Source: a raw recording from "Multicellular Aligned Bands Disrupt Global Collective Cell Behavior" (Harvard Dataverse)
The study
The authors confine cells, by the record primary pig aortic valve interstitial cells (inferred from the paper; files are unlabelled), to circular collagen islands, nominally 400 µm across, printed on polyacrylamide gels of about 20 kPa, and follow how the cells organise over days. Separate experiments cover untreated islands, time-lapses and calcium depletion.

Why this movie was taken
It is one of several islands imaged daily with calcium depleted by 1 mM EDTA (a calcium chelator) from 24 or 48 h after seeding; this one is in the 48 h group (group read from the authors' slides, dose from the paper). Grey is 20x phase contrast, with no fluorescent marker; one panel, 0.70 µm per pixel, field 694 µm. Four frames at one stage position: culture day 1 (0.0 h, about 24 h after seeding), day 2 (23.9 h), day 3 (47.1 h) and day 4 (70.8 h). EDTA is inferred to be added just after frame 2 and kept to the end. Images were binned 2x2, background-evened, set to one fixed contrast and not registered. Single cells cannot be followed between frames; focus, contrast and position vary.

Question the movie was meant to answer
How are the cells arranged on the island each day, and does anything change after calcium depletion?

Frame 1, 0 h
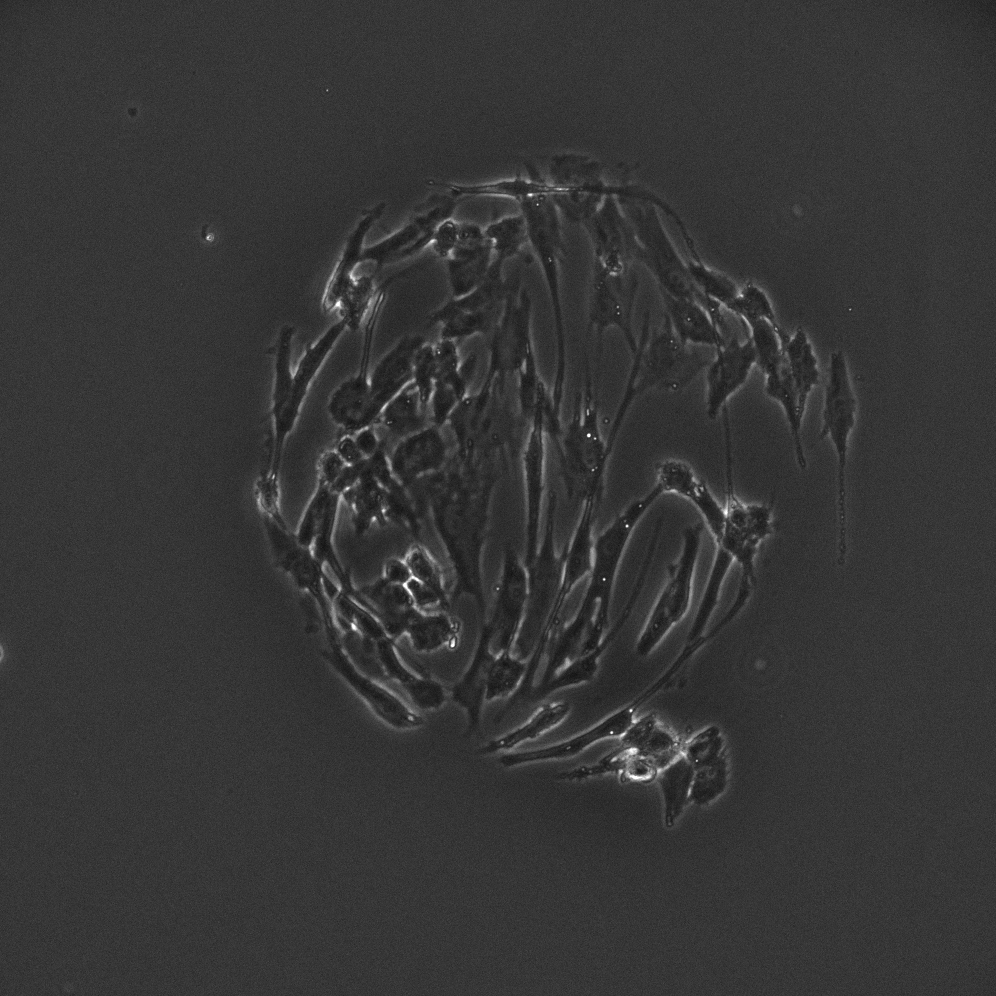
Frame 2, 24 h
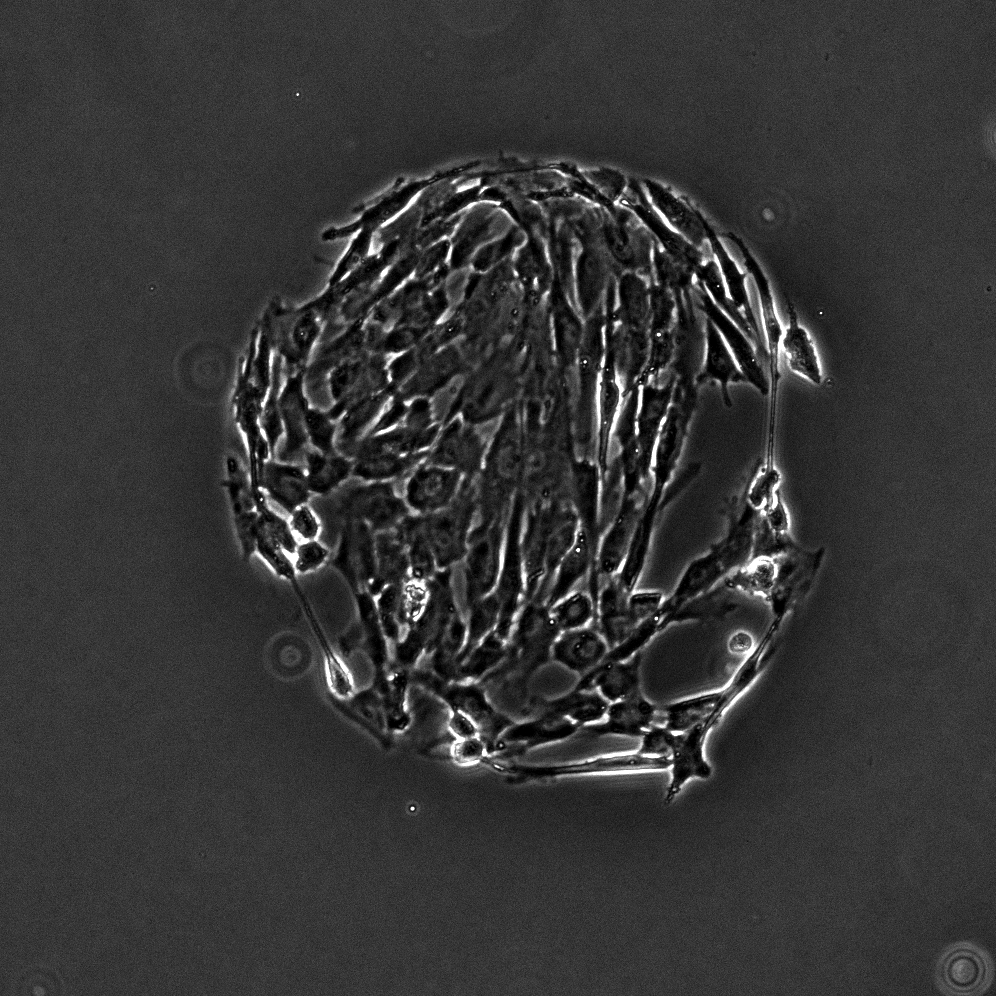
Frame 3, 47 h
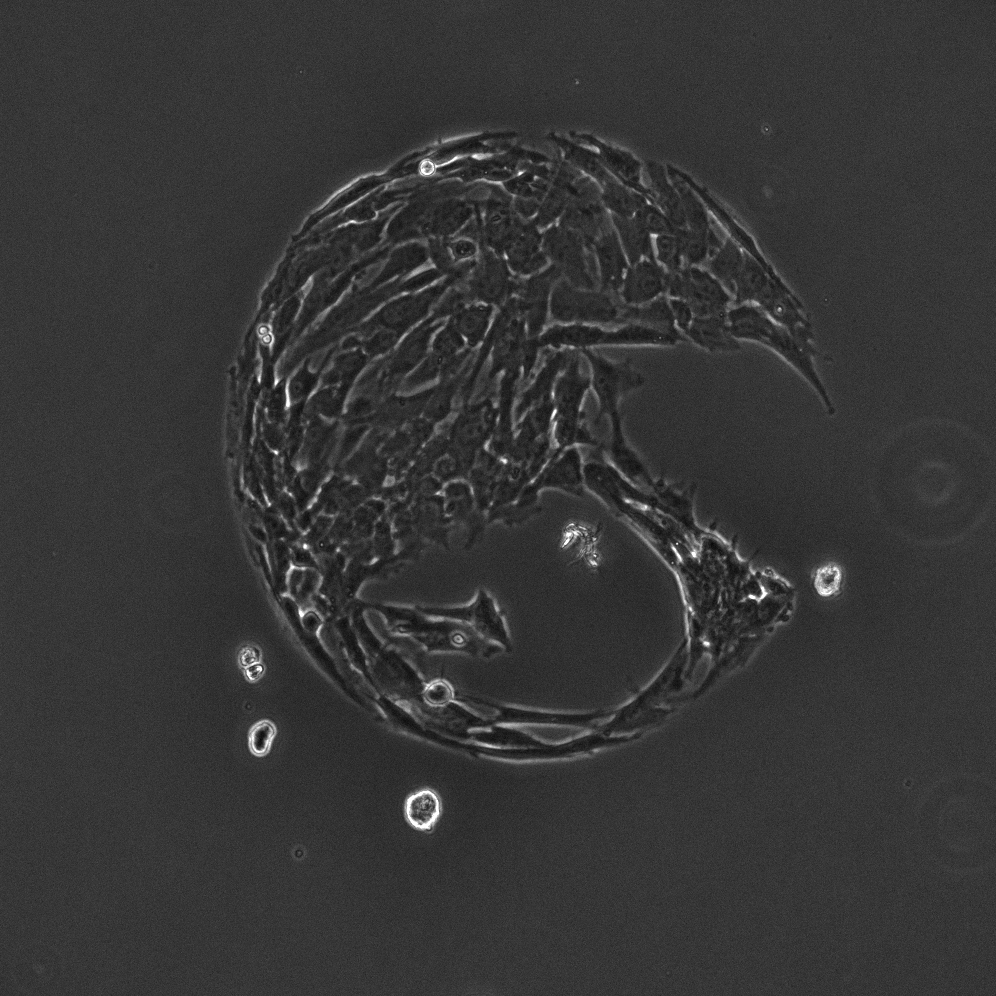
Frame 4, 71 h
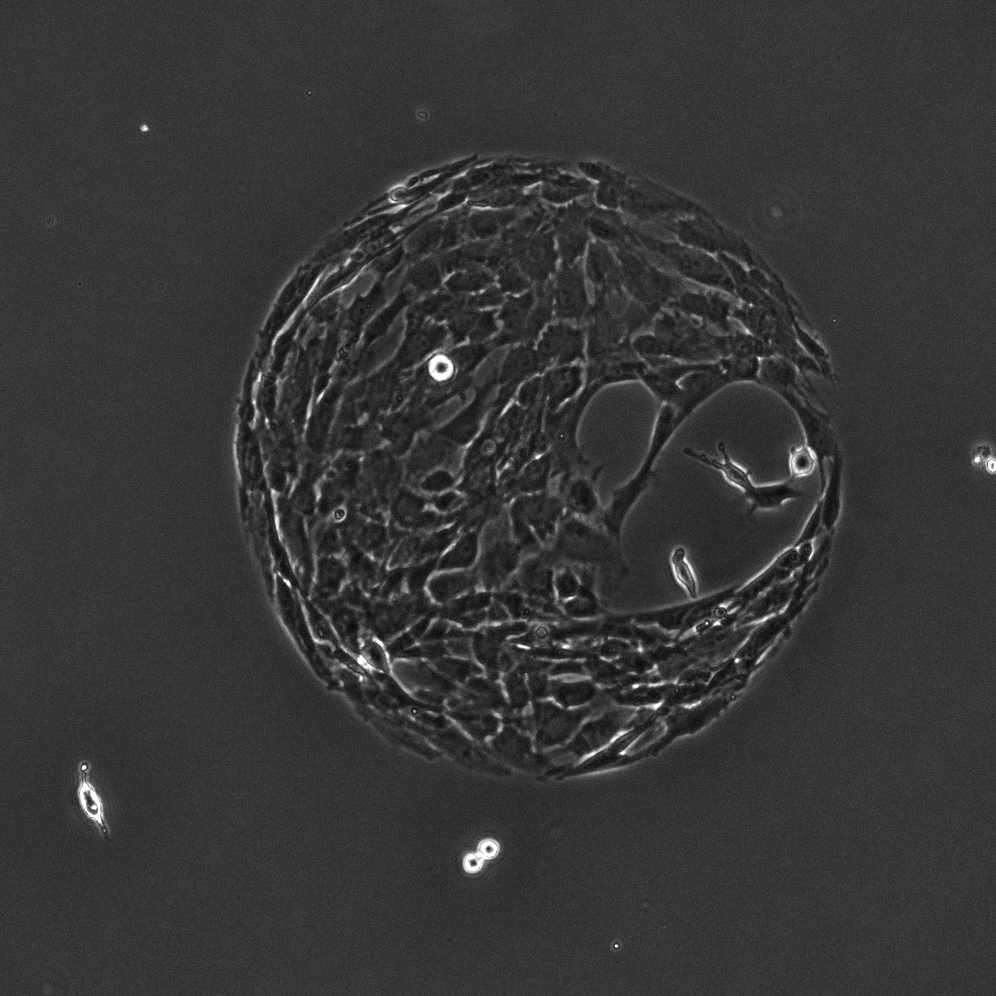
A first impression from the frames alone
The layer tears in the first presumed EDTA day, then largely refills with the chelator presumed still present. Seen: a nearly continuous layer at 24 h has a large interior hole and an open right notch at 47 h. By 71 h most of the opening is covered and cells are tightly packed. Inference: a lasting loss of cadherin or integrin adhesion should not permit such dense recolonisation. This could be one transient failure, adaptation to low calcium, or a tear unrelated to EDTA. Typical media hold more than 1 mM calcium, so 1 mM EDTA may leave a usable free pool. My notes record three other islands in this group that did not tear, so this is not a uniform drug response.

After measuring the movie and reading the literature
One cell island tore, then mostly refilled
On one of four heart-valve-cell islands given a calcium chelator at 48 h, gaps widened to about a quarter of the area and mostly closed a day later; the cause is untested because no untreated island was available.

What cannot be tested comes first. No untreated or mock-dosed island is in the list, free calcium is unknown, and cells cannot be tracked, so the cause of the tear and the source of the refilling cells are open.

What is seen is one large event, in 1 of 4 islands of the 48 h group. The layer covered about 91% of the fitted circle at culture day 2, 76% at day 3 and 91% at day 4, consistently at three thresholds. The day-3 openings have the texture of gel outside the island (1.13 against 1.15; cells 8.56), so they are not faded cells, and image processing does not explain them.

The layer was not whole beforehand. Gaps existed on the right and lower right at day 2, and that side was sparse, with thin scattered cells, at day 1. The right notch widened an existing weak region; most of the lower hole is new. Day-3 edges are smooth arcs with a multicellular band and a thin rim, which looks cohesive; tension is inferred.

Evidence against an ordinary, EDTA-independent tear should be stated plainly. Newly opened area on days 2-3 was 18-22% of the disc, against about 4% in each other interval. Large losses began on days 2-3 in 3 of 6 islands: this one and both 24 h islands. In A2_ROI11 a small gap also grew and shrank (2,104, 3,767, 997 um2). A chelator effect or a shared handling event therefore remains plausible. Against a chelator: 3 of 3 sister islands had no large tear, and 2 of 2 opened 24 h islands stayed intact across their first presumed EDTA day, then lost cover as separated cells without refilling, a different picture.

The refill is unremarkable. New cover lies at most 55 um from cells seen a day earlier, and this island closed a similar or larger share, 16-30%, before EDTA than the 18-20% closed afterwards. The reader's inference that lasting adhesion loss does not fit is reasonable, but adaptation, leftover calcium and no EDTA effect are not separated.

The record does not mention a tear and the paper could not be opened. The nearest opened work is PMC8478414, chelated fibroblasts on circular patterns, where alignment changed; hole formation (PMC13469578) and one-day fibroblast gap closure (PMC4799373) are known. What is left is one time course in valve cells. I favour an island-specific retraction at a weak region (about 50%), with EDTA triggering (25%) and handling (20%) live. The deciding test is hourly imaging through dosing in untreated, mock-dosed and EDTA islands.

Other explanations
(1) EDTA-triggered, transient loss of adhesion, then adaptation or leftover free calcium: about 25%. For: timing; opening five times the other intervals; small parallel gap in A2_ROI11. Against: 3 of 3 sister islands without a large tear; 2 of 2 24 h islands intact or denser across their own first presumed EDTA day, and their later loss is dispersed single cells, not a tear.
(2) Handling at the day 2-3 visit (medium change, pipetting) detaching part of the layer: about 20%. For: all 3 large losses began in that interval regardless of nominal dosing day; loose rounded bodies. Against: no direct record; 3 of 6 islands unaffected.
(3) Different islands, frame order or group label wrong: about 4%. Against: B1 shifts and stable diameter (446, 442, 438 um).
(4) Segmentation, focus or contrast artefact: about 1%. Against: opening texture equals outside gel; robust to threshold and shift.

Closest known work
Nearest: PMC8478414 (opened, passages only): rat embryonic fibroblasts on circular patterns, EGTA at 24 h, examined at 48 h. Same: confined round fibroblast layer under calcium chelation. Differs: alignment is the readout, boundary cells become circumferential, single-cell traction unchanged; passages read do not mention tear and refill. Left as new: a single tear-and-refill time course in valve cells.
PMC13469578 (opened, passages only): model of spontaneous holes that close or persist in monolayers, citing MDCK holes on soft polyacrylamide. Same: holes without a drug. Differs: a model, epithelial comparison.
PMC4799373 (opened, passages only): fibroblast gaps close within 24 h. Same: timescale. Differs: 3D collagen, surgical wound, no chelator.
PMC11285874 (not opened, abstract only): confined aggregates on micropatterns.

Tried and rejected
Hull-based coverage was replaced by circle-based coverage because a notch distorts the hull. Frame mix-up, alignment, threshold and bare-gel texture tests are in checks.
Could the processing have produced it? 2x2 binning, background division, fixed contrast and lack of registration cannot create cell-free areas with gel texture; saturation is below 0.5% of pixels in every frame. One frame per day can hide when and how fast it opened, and repeated opening and closing.
Measurements against the reading: the days 2-3 opening exceeds this island's other intervals about fivefold; large losses start on days 2-3 in 3 of 6 islands; small gap in A2_ROI11; B1_ROI9 narrows from 399 to 378 um by day 4; at k=4 sister open fractions reach 0.18 and the largest gap 7,376 um2, mostly low-contrast cells missed by the strict mask. For 24 h islands day-3 open fraction runs from 0.13-0.14 to 0.69-0.84 across thresholds, so only direction is used.
Not measured: cell counts, division, force, junctions. Withdrawn from the first draft: 'largely bare' right side at day 1 (thin cells are present), and 'EDTA may be ruled down by sisters alone'.

